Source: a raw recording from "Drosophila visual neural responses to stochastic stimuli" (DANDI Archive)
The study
The authors altered ion channel expression in single neuron types of the fly motion-detection circuit and asked how input timing sets the speed tuning of the direction-selective cells T4 (light edges) and T5 (dark edges). T4 receives excitation from Mi1 and Tm3 and inhibition from Mi4 and CT1.

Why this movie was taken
It is one of many recordings comparing manipulated flies with controls, not chosen for its content. A living female Drosophila with the potassium channel slowpoke overexpressed in Mi1 is imaged in the optic lobe by two-photon microscopy (930 nm). GCaMP6f in T4 and T5 brightens as calcium rises. Left: fluorescence, fixed contrast. Right: dF/F against each pixel's 25th percentile in the clip, -71.6% (black) to +212.6% (white), dim pixels damped. The clip covers 0-59.69 s in 195 frames (about 0.31 s each, 4 raw frames averaged), the first 780 of 12762 raw frames. Times assume 13 Hz; the series header says 3 Hz, taken as an error. Visual stimuli were used, but what was shown when is not stored; stripes or uniform flicker are probably stray stimulus light. Frames appear already motion-corrected; 181 raw frames were shifted back, leaving black margins and possible jumps. Bleaching is uncorrected, orientation may be rotated or mirrored, scale is unknown, and no structure is labelled.

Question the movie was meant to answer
Does T4/T5 calcium fluorescence change during this stretch of the session, and if so where and when, as distinct from movement, noise or stray light?

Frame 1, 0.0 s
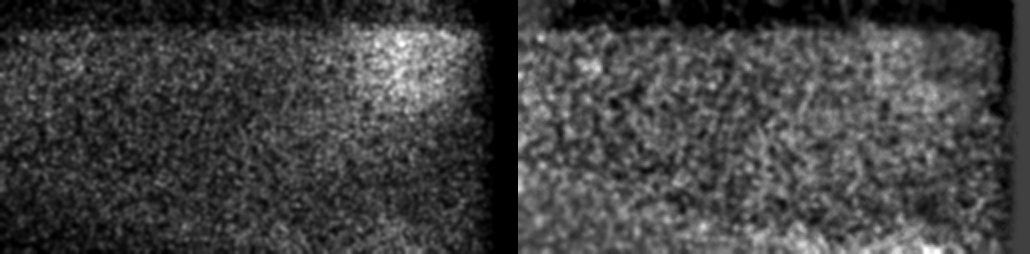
T4 and T5 are the fly's first direction-selective neurons for light and dark edges. From other work, T4 dendrites lie in the medulla and T5 dendrites in the lobula, and both send axons into the four lobula plate layers, each tuned to one direction. A T4 cell responds when excitation from Mi1 and Tm3 arrives in the right order relative to inhibition from Mi4 and CT1, so motion one way drives calcium entry and the opposite way is suppressed. Here Mi1 carries extra slowpoke, a calcium-activated potassium channel that probably repolarises Mi1 sooner and shortens the excitation reaching T4. The experiment asks whether this shifts T4's preferred speed; GCaMP6f reports only the T4/T5 output, not Mi1 itself.

At the start, one compact patch of neuropil holds most of the GCaMP6f signal, probably densely packed T4/T5 processes, while the surrounding tissue is dim. That brightness may reflect indicator density as much as calcium: in dF/F the patch stands only modestly above its own low-percentile baseline, with no sharply active terminals. The mottling elsewhere looks like photon noise, and the strong dF/F along the far tissue edge could be displacement or stray light. No clear response is identifiable yet.

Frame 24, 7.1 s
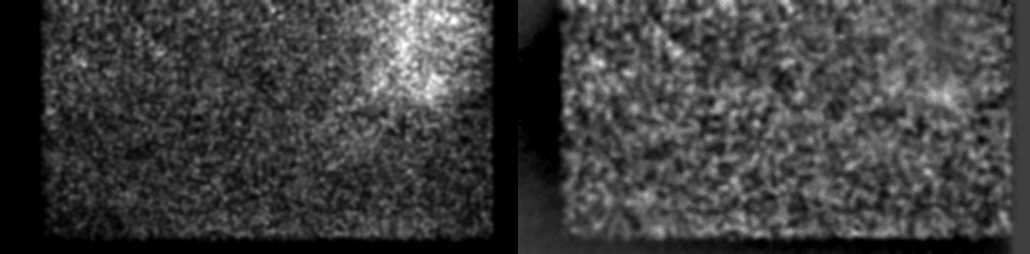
T4/T5 calcium shows no clear stimulus-like response over these seven seconds: the neuropil patch stays bright, and no transient sweeps across it or the dim neuropil as a moving edge should make it do. The one candidate is a small knot at the patch's lower border, which looks brighter by 1.2 s and still modestly raised at 7.1 s. Because GCaMP6f normally decays within about a second, a signal lasting this long would need sustained or repeated input to a few T4/T5 processes. More simply, the knot is a standing dense cluster: once the patch's own movement is allowed for, it is already there in the first second and changes little relative to the rest of the patch. Its raised dF/F probably comes from the tissue lying slightly lower here than it usually does. A small bright process near the far edge is likewise present throughout, so it too is structure rather than activity.

The high dF/F along the far tissue edge now looks even less like activity: it persists patchily while that tissue is in view and is gone when the margin covers it. Pixels that are often blank would have a falsely low baseline, probably inflating their dF/F.

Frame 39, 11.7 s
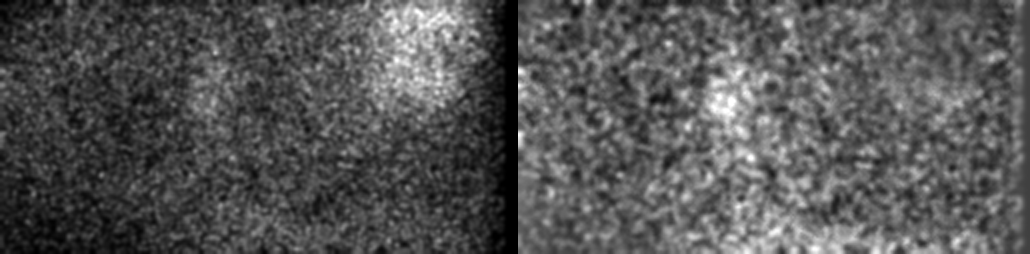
T4/T5 calcium very probably begins a travelling wave near the end of this interval, the first clear candidate response. Until 10.5 s the dim neuropil shows only noise. At 10.8 s a glow appears at the inner, lower border of the bright patch; at 11.1 s it is an oblique band in the dim tissue, by 11.4 s a brighter group lies farther out, and by 11.7 s the group is near the middle of the dim neuropil while the tissue behind it fades. Many neighbouring pixels rise together, in raw fluorescence as well as dF/F, so photon noise is unlikely.

Because the optic lobe is retinotopic, an edge crossing the eye would recruit neighbouring columns in turn, and four successive positions, each farther from the patch, fit that. The outward order remains when the patch's own movement is allowed for, so a sideways slide cannot explain it. A control fly from the same study, recorded over the same stretch, also starts a travelling burst at about 11.4 s, which makes a chance focus change unlikely and a shared stimulus probable.

The whole field, dark tissue included, also starts to rise by a similar absolute amount, as stray light from a brightening screen would do. If the edge is bright, the responding cells are probably T4, since T4 answers brightening and T5 darkening [PMC5582866]. The patch itself brightens by only about 5%, within the range of its noise.

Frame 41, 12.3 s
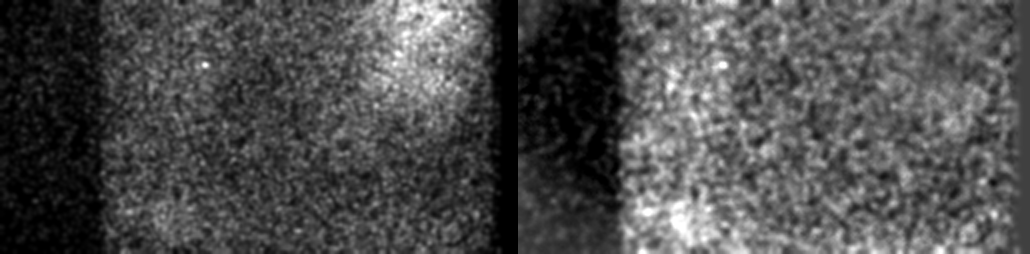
T4/T5 calcium continues to travel away from the bright patch, now as a band of processes with two strong parts. At 12.0 s the group seen at 11.7 s has moved outward but not dimmed, and a second, lower group in the same band glows strongly; at 12.3 s the lower group is at its brightest and farther from the patch, while the upper one weakens. Both are raised in raw fluorescence as well as dF/F.

An elongated, advancing band is what a moving edge should produce as it recruits successive retinotopic columns, while GCaMP6f decays behind it. The advance persists when the patch's movement is subtracted, and in the control fly activity shifts steadily in one direction over the same time, so visual drive is the best reading although the stimulus itself is not recorded.

The dim neuropil is also broadly raised, which is not all calcium: dark tissue rises too, so part of it is probably stray stimulus light. At 12.3 s a wide blank margin lies close to the band and may inflate the dF/F beside it. The single bright point is probably noise.

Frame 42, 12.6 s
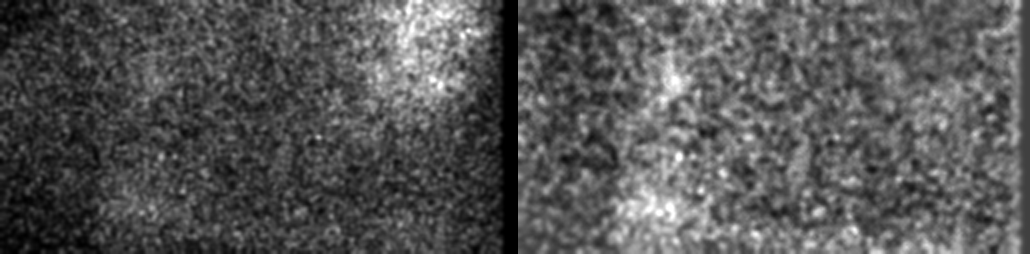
The calcium wave in T4/T5 continues outward: both groups in the band, upper and lower, now lie farther from the bright patch than at 12.3 s, with the lower one still the brighter although past its peak. Both are visible in raw fluorescence as well as dF/F, and the neuropil they have left behind is fading, as expected if calcium influx moves to new columns while GCaMP6f decays in those already passed.

The return of tissue hidden by the margin at 12.3 s gives a useful control. This tissue is mostly near its baseline, so the raised band has its own outer limit and is flanked by quieter neuropil. That weakens my concern that margin-inflated dF/F created the signal. The patch barely moves and does not brighten, so a uniform sideways slide remains unlikely. Because the registration shift changed sharply between these frames, though, a focus change or uneven tissue movement could still contribute.

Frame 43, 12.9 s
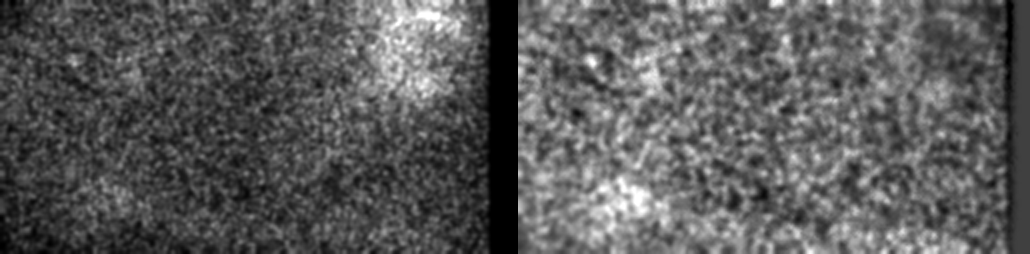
T4/T5 calcium remains high in the lower group of processes, while the upper group fades, as expected if its calcium influx has ended and GCaMP6f is decaying. The persistent group is still a cluster of many raised pixels, visible in raw fluorescence too, so photon noise is unlikely.

The bright patch now moves the same way as both groups, and the margin widens, so part of their apparent advance is tissue movement. The drop in dF/F where the patch's outer part used to lie is best read as tissue leaving those pixels, not as inhibition of T4/T5. With the patch's shift subtracted, however, both groups still move outward, the lower one clearly and the upper one by less. The wave therefore very probably continues to recruit neighbouring columns, although uneven tissue movement makes its speed at this step uncertain. The broad rise near the far edge probably also contains stray stimulus light, since dark tissue brightens too.

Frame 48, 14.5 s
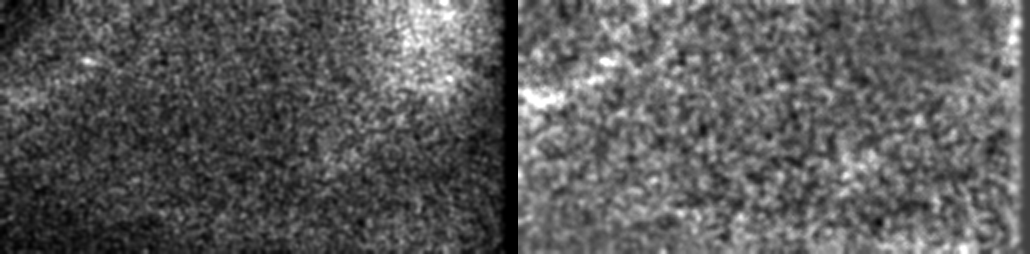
The T4/T5 processes in the lower-lying group return to near baseline, and a different set near the tissue's far edge probably becomes active. The first group weakens at 13.2 s, is diffuse by 13.5 s and barely distinguishable from noise by 13.8 s. Fading over roughly a second fits calcium entry ending and GCaMP6f decaying, although tissue was still shifting.

At 14.2 s a faint oblique band appears well away from that group, and by 14.5 s it is a chain of bright spots ending in a strong focus at the far edge. Raw fluorescence rises too, so a falsely low baseline cannot explain it all. A weaker, roughly parallel band lies in the dim neuropil beside the patch. Two bands could be separate columns driven by a repeating pattern, but that is a guess.

The new signal coincides with the margin narrowing, so movement could have brought bright processes into view. The bright rim beside that margin is probably a baseline artefact. The patch itself shows no clear response.

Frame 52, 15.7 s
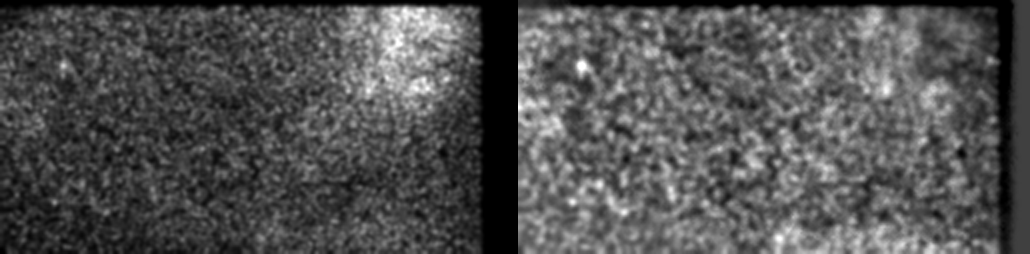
T4/T5 processes in the oblique chain near the tissue's far edge lose most of their signal within about 0.3 s. A weak glow remains at 14.8 and 15.1 s and is nearly lost in noise by 15.4 s. The margin and bright patch barely move during this fade, so a sideways slide cannot explain it. This strengthens the reading that a brief calcium entry ended and GCaMP6f decayed, although a focus change is still possible. The weaker parallel band beside the patch is also indistinct by 14.8 s, too brief to support my repeating-pattern guess.

At 15.7 s the tissue shifts again. The patch moves toward the far edge, and dF/F rises along its inner and lower borders while staying low where its outer part had been, so this is probably displacement rather than new T4/T5 activity.

One compact spot near the far edge stands out at 15.7 s in raw fluorescence too. Allowing for the shift, it coincides with a small bright process that has been there since the first seconds of the movie, so it is standing structure carried onto dimmer pixels, not a new calcium event.

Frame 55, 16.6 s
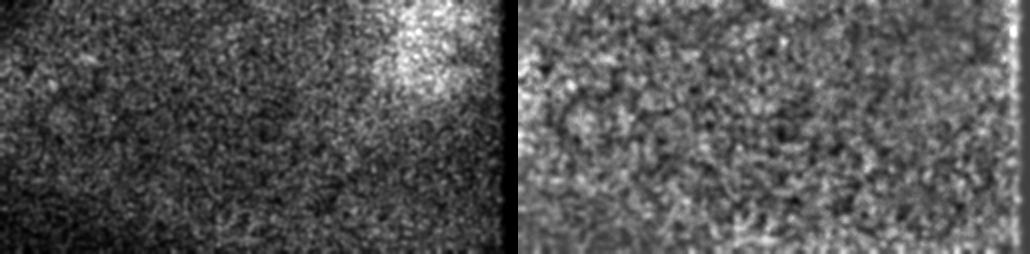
T4/T5 calcium shows no convincing new response here; most of the change is tissue returning from a displacement. At 16.0 s the bright patch is still displaced toward the far edge, with dF/F raised along its inner and lower borders. Once the registration shift reverses at 16.3 s, the patch returns and those borders fall to near baseline together. This supports my earlier reading of displacement.

The compact spot near the far edge stays put at 16.0 s. At 16.3 and 16.6 s a faint glow, then a short streak, lies about where the shift should carry it, with little dF/F. It behaves as a standing bright process should when it crosses pixels with a dimmer baseline and then returns to its usual place.

At 16.6 s a weak diffuse glow appears nearby, too faint and brief to call T4/T5 activity. The field as a whole stays brighter than before the wave, in dark tissue as well as neuropil, which fits stray light from a screen left bright rather than lasting calcium. The bright rim beside the margin is probably a baseline artefact.

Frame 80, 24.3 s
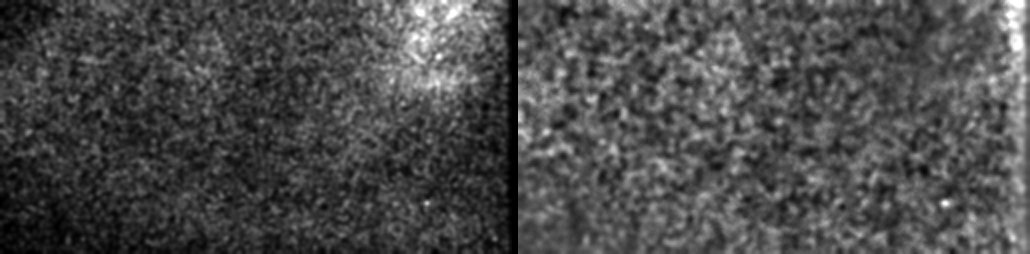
A second wave of T4/T5 calcium probably crosses the dim neuropil near the end of this interval, after several seconds without a convincing response. At 17.8 s the borders of the bright patch rise in dF/F as the tissue shifts sharply, which is best read as displacement. A thin streak near the far edge at 19.1 s is probably a standing process shifting in position or focus. By 20.3 and 21.8 s the dim neuropil has no band or cluster.

At 22.8 s a group at the patch's inner, lower border brightens, in raw fluorescence and modestly in dF/F. It is an oblique band in the dim tissue at 23.1 s, lies farther out at 23.4 and 23.7 s, and at 24.0 s is a compact focus well away from the patch, which is fading by 24.3 s. The band travels while the patch hardly moves sideways at first, so recruitment of successive retinotopic columns explains it better than a slide. The patch itself rises by roughly 8% at 23.1 s, a small but probably real response.

The order repeats the outward wave that began at 10.8 s, 12 s earlier. The control fly also has a second burst at 23.1 to 24.6 s, travelling the same way as its first, so a repeated stimulus is probable. This time the field-wide stray light is starting to fall, as it would behind a dark edge, so the responding cells may be T5. The isolated bright point is probably noise.

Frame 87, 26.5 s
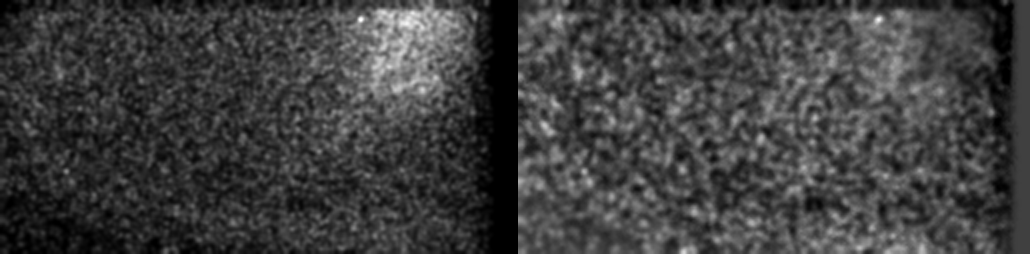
The second T4/T5 calcium wave dies away. The faint cloud left in the dim neuropil at 24.3 s becomes a broad, weak glow at 24.6 s and is lost in noise by 24.9 s, while the bright patch barely moves. That fade is compatible with calcium entry ending and GCaMP6f decaying. No bright focus follows near the tissue's far edge and no oblique chain appears by 26.5 s, so this wave is weaker and shorter-lived than the one about 12 s earlier. A dark edge driving T5 rather than T4 could explain the difference, but that is a guess.

The whole field dims over the same seconds, in dark tissue as well as neuropil and by a similar absolute amount. Screen light being withdrawn explains this better than inhibition of T4/T5, and it fits a screen left dark behind the edge.

At 25.2 and 26.5 s the patch shifts inward and its inner and lower borders rise in dF/F, but they return to baseline with the patch at 25.8 s. That reversal fits tissue displacement, not T4/T5 activity. The isolated bright point at 26.5 s is probably noise.

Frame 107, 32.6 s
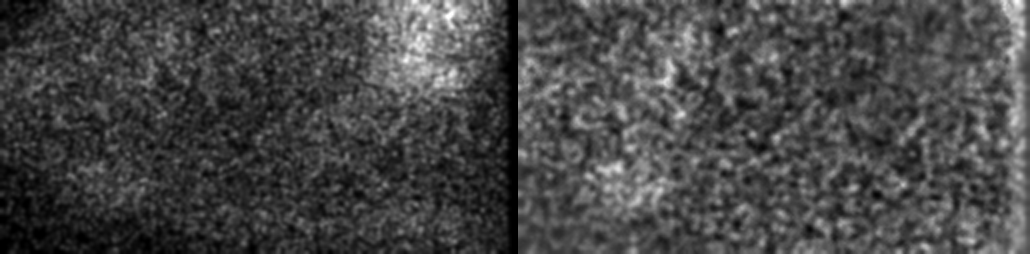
T4/T5 processes near the far edge probably become active at the end of this interval, after about seven seconds without a convincing response. From 27.4 to 31.7 s the dim neuropil stays near baseline, and small dF/F changes along the bright patch's inner border come and go with its displacement. At 32.3 s a faint glow appears low in the tissue near the far edge. By 32.6 s it is a compact cluster, and a looser group brightens higher up, joined to it by weaker signal. Both are visible in raw fluorescence and span many pixels, so photon noise is unlikely. Together they look like one oblique band, which could be a single row of retinotopic columns crossed by an edge.

The patch lies slightly away from the far edge here. Such a slide should carry dimmer edge tissue toward the lower cluster, so it explains this rise poorly. A control fly begins a burst within about a second of this one, which again points to a shared stimulus. The patch shows no clear response, and the bright rim beside the narrowing margin is probably a baseline artefact.

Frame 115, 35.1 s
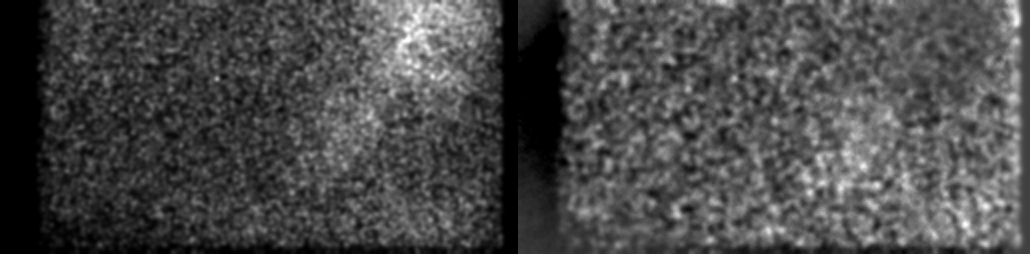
A wave of T4/T5 calcium crosses the dim neuropil from near the far edge toward the bright patch, the clearest sweep so far. The lower cluster glows nearer the patch at 32.9 and again at 33.5 s, then joins the upper group as one irregular band at 33.8 to 34.2 s. By 34.5 to 34.8 s its lower end reaches the tissue below the patch and its oblique upper part approaches the patch's inner border. At 35.1 s a diffuse glow lies just below that border in raw fluorescence as well as dF/F, with the starting tissue no longer standing out. The journey takes just under three seconds.

The patch hardly moves sideways until a small shift at 35.1 s, so displacement cannot carry the band this far. Successive retinotopic columns being driven by a moving edge, with GCaMP6f decaying behind it, explains this best.

The sweep runs opposite to the waves that began at 10.8 and 22.8 s. In the control fly the burst of the same moment, 33.5 to 35.4 s, also runs opposite to its two earlier ones, so a reversal of stimulus motion is the likely cause. The field-wide stray light rises again, which suggests a bright edge and hence T4.

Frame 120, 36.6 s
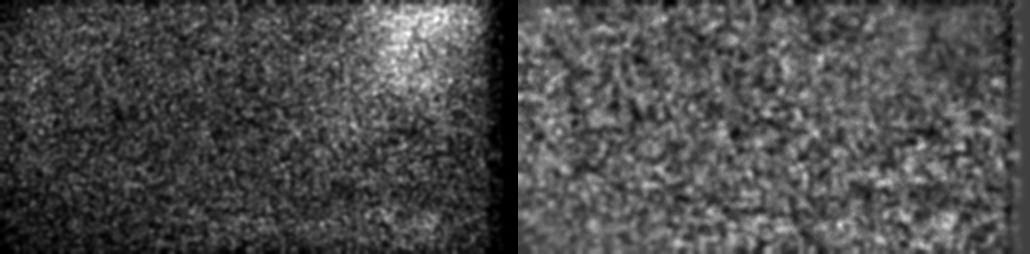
The T4/T5 calcium wave passes below the bright patch and ends, and the dim neuropil is left without a band. The glow seen at 35.1 s drops sharply by 35.4 s, while weaker signal from the band's lower end runs on beneath the patch toward the margin until about 35.7 s, with little left by 36.3 s. The patch stays nearly in place sideways, so a sideways slide cannot explain the loss. Calcium entry ending and GCaMP6f decaying fits the timing.

No distinct band continues into the patch, which brightens by only about 5% at 35.1 and 35.4 s. That small rise comes when the wave arrives beside it, so some of its processes may respond weakly; a dense, bright baseline would shrink any fractional rise, and most of its processes may serve other columns. These are guesses.

The whole field stays brighter than before the wave, dark tissue included, as stray light from a screen left bright would make it. A thin streak near the far edge at 35.4 and 36.0 s, like the one at 19.1 s, is probably a standing process drifting in and out of focus. When the margin there clears at 36.6 s, the uncovered tissue shows no new wave.

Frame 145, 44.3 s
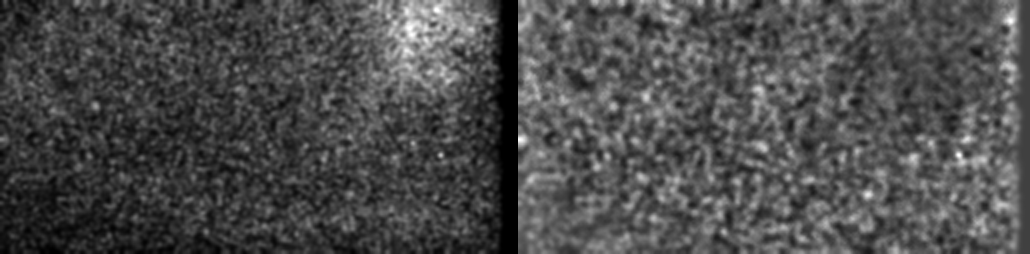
T4/T5 calcium returns to rest for this interval: no band or cluster in the dim neuropil stands above noise in both raw fluorescence and dF/F, and nothing like the earlier sweeps crosses it. Slight mottled brightening at 39.1 s is too weak and scattered to call a response.

The field-wide light offset that came with the last wave stays on throughout, in dark tissue as well as neuropil. A screen held steadily bright would produce exactly this pairing, constant stray light and quiet motion detectors, because T4 and T5 answer a moving change in brightness rather than steady light. What was actually on the screen is not stored, so this remains an inference.

The bright patch changes texture, with a sharper inner border at 40.6 s and a more diffuse look at 43.1 s, and a compact knot shows in it from about 39.7 s, while its dF/F stays low. Small movements or focus changes probably explain this better than calcium entry. The rim beside the margin is probably still a baseline artefact.

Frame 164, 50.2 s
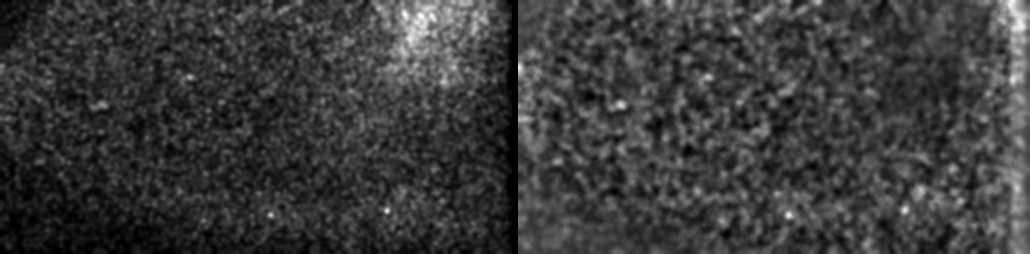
A fourth brief wave of T4/T5 calcium probably crosses the neuropil in this interval, ending the rest that followed the previous one. The tissue is quiet until about 45.8 s. At 46.2 to 46.5 s processes near the far edge and a diffuse area in the middle of the dim neuropil brighten, with a compact bright knot at the patch's inner border at 46.5 s. At 46.8 s this is an elongated band along that border, in raw fluorescence as well as dF/F; at 47.1 s it hugs the patch, and by 47.7 s it is gone. The order is inward, like the wave of 32.3 to 35.7 s, and the patch brightens by about 5% as the band reaches it. The patch is displaced outward and upward at this moment, which muddies the shape, but allowing for that shift leaves the band in place.

The control fly has a burst from 45.8 to 47.7 s that also runs the same way as its preceding one, so a shared stimulus is probable. Stray light falls across the whole field at the same time, dark tissue included, as behind a dark edge; these responses are therefore probably T5. The lower dF/F of the dim neuropil afterwards is mostly this loss of light, not inhibition.

From 48 to 50.2 s no band or focus follows. Short streaks near the far edge at 47.4 and 50.2 s are probably standing processes shifting in focus, and a faint area well below the patch at 49.2 and 50.2 s is too weak to call activity.

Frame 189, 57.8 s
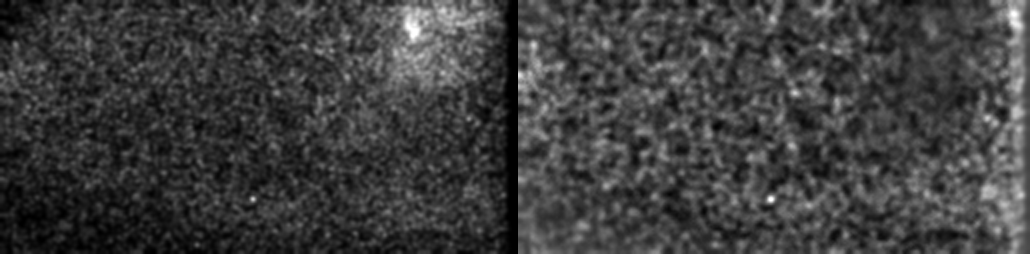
T4/T5 calcium stays near rest in the dim neuropil, so the quiet period since the last wave, at about 47 s, now lasts some ten seconds. No band or focus travels between columns. The weak candidate below the patch does not develop into a cluster, which favours noise or focus change. The streak near the far edge is also gone by 51.4 s. The field-wide stray light stays low and steady, which fits a dark, unmoving screen giving these motion detectors nothing to report.

Inside the bright patch a few T4/T5 processes form a compact knot. It is clear from 54.5 s to 57.8 s, even across the registration shift at 55.4 s, and its dF/F rises only slightly, so those pixels are often nearly this bright. A similar knot lies at about the same place in the patch in the previous fifteen seconds, coming and going in sharpness, so this is probably a dense cluster returning to focus; sustained calcium entry is less likely but not excluded. The mild dF/F rise beside the margin is probably a displacement or baseline artefact.

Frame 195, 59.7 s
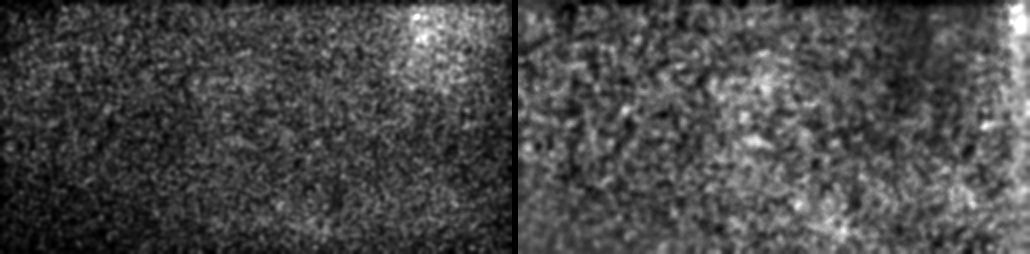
A new wave of T4/T5 calcium begins as the clip ends, breaking a quiet period of about 11 s. The dim neuropil has no band until 58.5 s; at 58.8 s a diffuse oblique glow extends from the bright patch's inner, lower border, in raw fluorescence as well as dF/F. The glow is weak and spread out at 59.1 s, farther from the patch as a broad band at 59.4 s, and farther still at 59.7 s, when it looks like an irregular chain of groups.

This order repeats the outward waves that began at 10.8 and 22.8 s and fits successive retinotopic columns being driven by a moving edge. The registration shifts sharply here, but the patch moves little until 59.7 s, when it moves outward, opposite to the band, so sideways displacement explains it poorly. The control fly also becomes active at 59.4 s, which makes drifting focus an unlikely cause.

Five waves have now begun, at about 10.8, 22.8, 32.3, 46 and 58.8 s, near 12 s apart on average, in the order outward, outward, inward, inward, outward. Stray light rises with the first, third and fifth and falls with the second and fourth, as if bright and dark edges alternated. A repeated stimulus cycle restarting here is the simplest explanation, probably driving T4 with this bright edge. The patch shows no convincing response, and the clip stops before the wave's end.

